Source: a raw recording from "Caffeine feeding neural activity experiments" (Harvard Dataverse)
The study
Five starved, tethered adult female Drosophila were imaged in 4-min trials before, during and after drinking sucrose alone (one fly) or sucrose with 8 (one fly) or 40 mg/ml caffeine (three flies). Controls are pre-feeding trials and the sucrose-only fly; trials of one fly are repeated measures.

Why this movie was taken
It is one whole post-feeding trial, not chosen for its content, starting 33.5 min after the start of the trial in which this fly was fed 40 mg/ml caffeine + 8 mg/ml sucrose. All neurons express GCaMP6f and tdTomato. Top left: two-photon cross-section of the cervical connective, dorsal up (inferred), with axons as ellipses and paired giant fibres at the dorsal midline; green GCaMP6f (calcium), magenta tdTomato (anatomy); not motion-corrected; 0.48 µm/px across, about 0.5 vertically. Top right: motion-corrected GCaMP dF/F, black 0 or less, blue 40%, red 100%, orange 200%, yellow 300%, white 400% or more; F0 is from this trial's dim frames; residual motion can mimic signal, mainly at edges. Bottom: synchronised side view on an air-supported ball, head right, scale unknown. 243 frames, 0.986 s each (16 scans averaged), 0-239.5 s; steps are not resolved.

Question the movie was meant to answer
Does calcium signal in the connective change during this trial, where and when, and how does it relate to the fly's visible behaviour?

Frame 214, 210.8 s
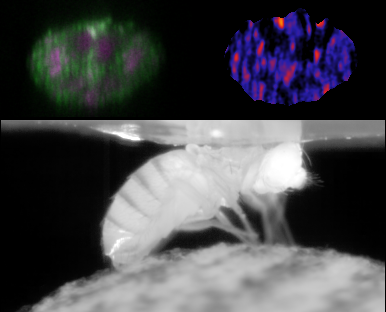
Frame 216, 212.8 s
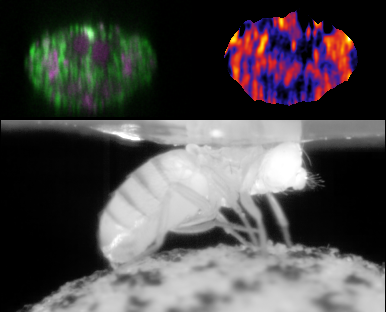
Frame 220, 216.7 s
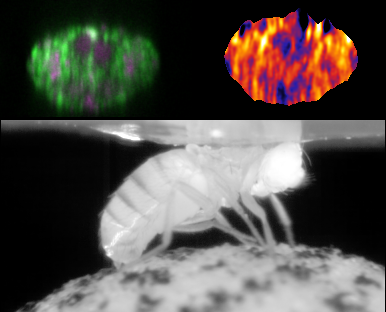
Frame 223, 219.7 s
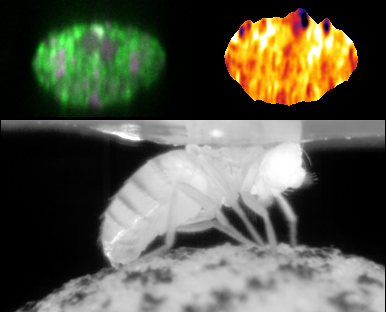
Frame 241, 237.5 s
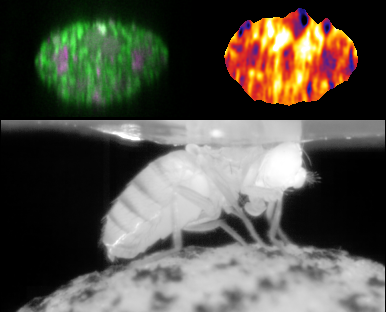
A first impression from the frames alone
A connective-wide calcium surge builds while the fly is almost motionless, then partly reverses. Seen: dF/F is patchy at 210.8 s. It rises in both flanks by 211.8-212.8 s, in most of the section by 216.7 s, and reaches the 400% display limit over more than half of it at 225.6 s. It has partly cleared by 232.6-239.5 s. The ball is sharp and the legs planted throughout, whereas earlier stepping gave only weak signal. Raw GCaMP fills the gaps between axons without matching tdTomato brightening, and the surge keeps growing as the tissue drifts back. Inference: nearly all axons share one disturbance, such as spreading depolarisation, caffeine-promoted store release or seizure-like firing. I recall the source paper reporting large activity waves after concentrated caffeine, so the surge may be known; its mechanism and its separation from movement are less settled.

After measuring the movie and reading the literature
Caffeine-fed fly's nerve surge is already published
About 37 minutes after the start of a high-caffeine feeding trial, one fly stopped walking and went stiff while calcium across almost the whole neck nerve bundle rose more than four-fold, matching a caffeine wave its authors already described; the rise was at first stronger along the two sides.

What could not be tested comes first. No other high-caffeine fly and no pre-feeding trial of this fly was available, and nothing records voltage, potassium or spikes. So caffeine as cause, and every mechanism, is untested here. The count is one event in one fly.

That event is real. The fly walks for about 210 s with connective GCaMP almost flat. Around 210.8 s the proboscis retracts, the legs bunch and walking ends. In the same second, at this sampling, GCaMP starts to climb: two-fold by 216 s, 4.7-fold at 224.7 s, 2.6-fold at the end. Of 183 blocks, 181 at least double; both giant fibres exceed a six-fold level.

Could processing have made it? The tissue jumps about 10 pixels at onset and is still about 5 pixels off at peak. But the sum over the unregistered panel rises 4.8-fold, and frames displaced as much as 4 pixels or more elsewhere reach only 1.31. Averaging 16 scans hides events faster than a second, including which came first, posture or calcium. The clip ends before full recovery. Contrast saturates in up to 6.7% of the section.

Two corrections to the first reader. The tdTomato channel does brighten, to 1.49, probably bleed-through. And the fly is rigid with small movements, not motionless, especially at onset.

The same measurements in four sucrose or low-caffeine movies, from two flies, never exceed 1.35.

Within the event the flanks are brighter early: 40 of 45 flank blocks pass 50% by frame 216, against 40 of 60 core and 12 of 36 ventral blocks, and the giant fibres at frame 220. This is graded, not a clean sequence. Peaks fall within one frame everywhere except the giant fibres, which peak two to three seconds later and retain 70%. The flank-to-core ratio, 1.46, is only slightly above a sucrose fly's 1.41, although absolute flank level is higher.

Hermans et al. 2022 (PMC9411199) already reports connective-wide waves more than 29 minutes after concentrated caffeine, with rigid pose and micromovements and giant fibres last and sustained. Its dorsomedial-first order I could not resolve. It leaves the origin open. I could not view its figures or movies.

A spreading-depolarisation-like event is my leading guess (40%), by analogy with potassium surges and comas in flies (PMC3236231); seizure-like firing is close behind. Movements continuing at the peak speak against complete shutdown.

What remains possibly new is the flank-weighted start tied to the posture change, seen once. Aligning onsets of all recorded waves at 16 Hz would test it. Overall: a known finding, confirmed.

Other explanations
1. Motion, focus or registration artefact making the surge, <2%. For: ~10 px jump at onset, residual ~5 px offset at peak. Against: the unregistered whole-panel sum gives 4.81x; tdTomato plane kept; 105 frames displaced >=4 px in four other movies reach at most 1.31x.
2. The early flank bias is deformation or ordinary movement-related signal, ~35%. For: it coincides with the jump, and the flank/core ratio, 1.46, is hardly above the 1.41 reached in sucrose fly 1. Against: flank level ~2x versus at most 1.56x there; displaced frames reach a ratio of 1.29.
3. Stopping alone explains the whole surge, <3%: 71 still frames in the four other movies are at most 1.06x.
4. Illumination or gain step, <1%: smooth, region-specific.
5. Caffeine store release, ~15%; untested; the authors call it possibly unlikely after ingestion.
6. Terminal cell death alone, ~5%. Against: signal falls; some flies had several waves. For: high-dose flies did not recover, and recovery here is incomplete.

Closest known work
PMC9411199 (opened): nearest; same dataset and phenomenon, delay, rigid pose, giant fibres last and sustained. Left as new: only the flank-weighted early rise within about 1 s of the posture change, seen once. PMC3236231 (passages opened): fly brain, ouabain or anoxia, potassium surges, with ouabain comas; same arrest with mass disturbance, no caffeine, connective or calcium imaging. PMC10076225 (passages opened): ascending neurons encode walking, resting, proboscis extension; relevant to the early stage, not connective-wide. PMC5579280 (not opened; abstract): locust spreading depolarisation in chill coma. PMC4749298 (not opened; opening only): Drosophila calcium seizure assay.

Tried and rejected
Rejected: my first statement that peak order exactly matches the paper; with 183 blocks it is resolved only for the giant fibres. Excluding saturated blocks did not change this. Rejected: strict flank-before-core onset; it is graded. Rigid registration left tdTomato correlation 0.88-0.95, so optic flow was used. A slow pre-event rise to 1.15x overlaps leg movement; not claimed as a precursor. Searches for fly caffeine toxicity, seizures and nerve-cord calcium waves gave no closer paper. Not runnable: other high-caffeine flies, pre-feeding trial, full 16 Hz data.

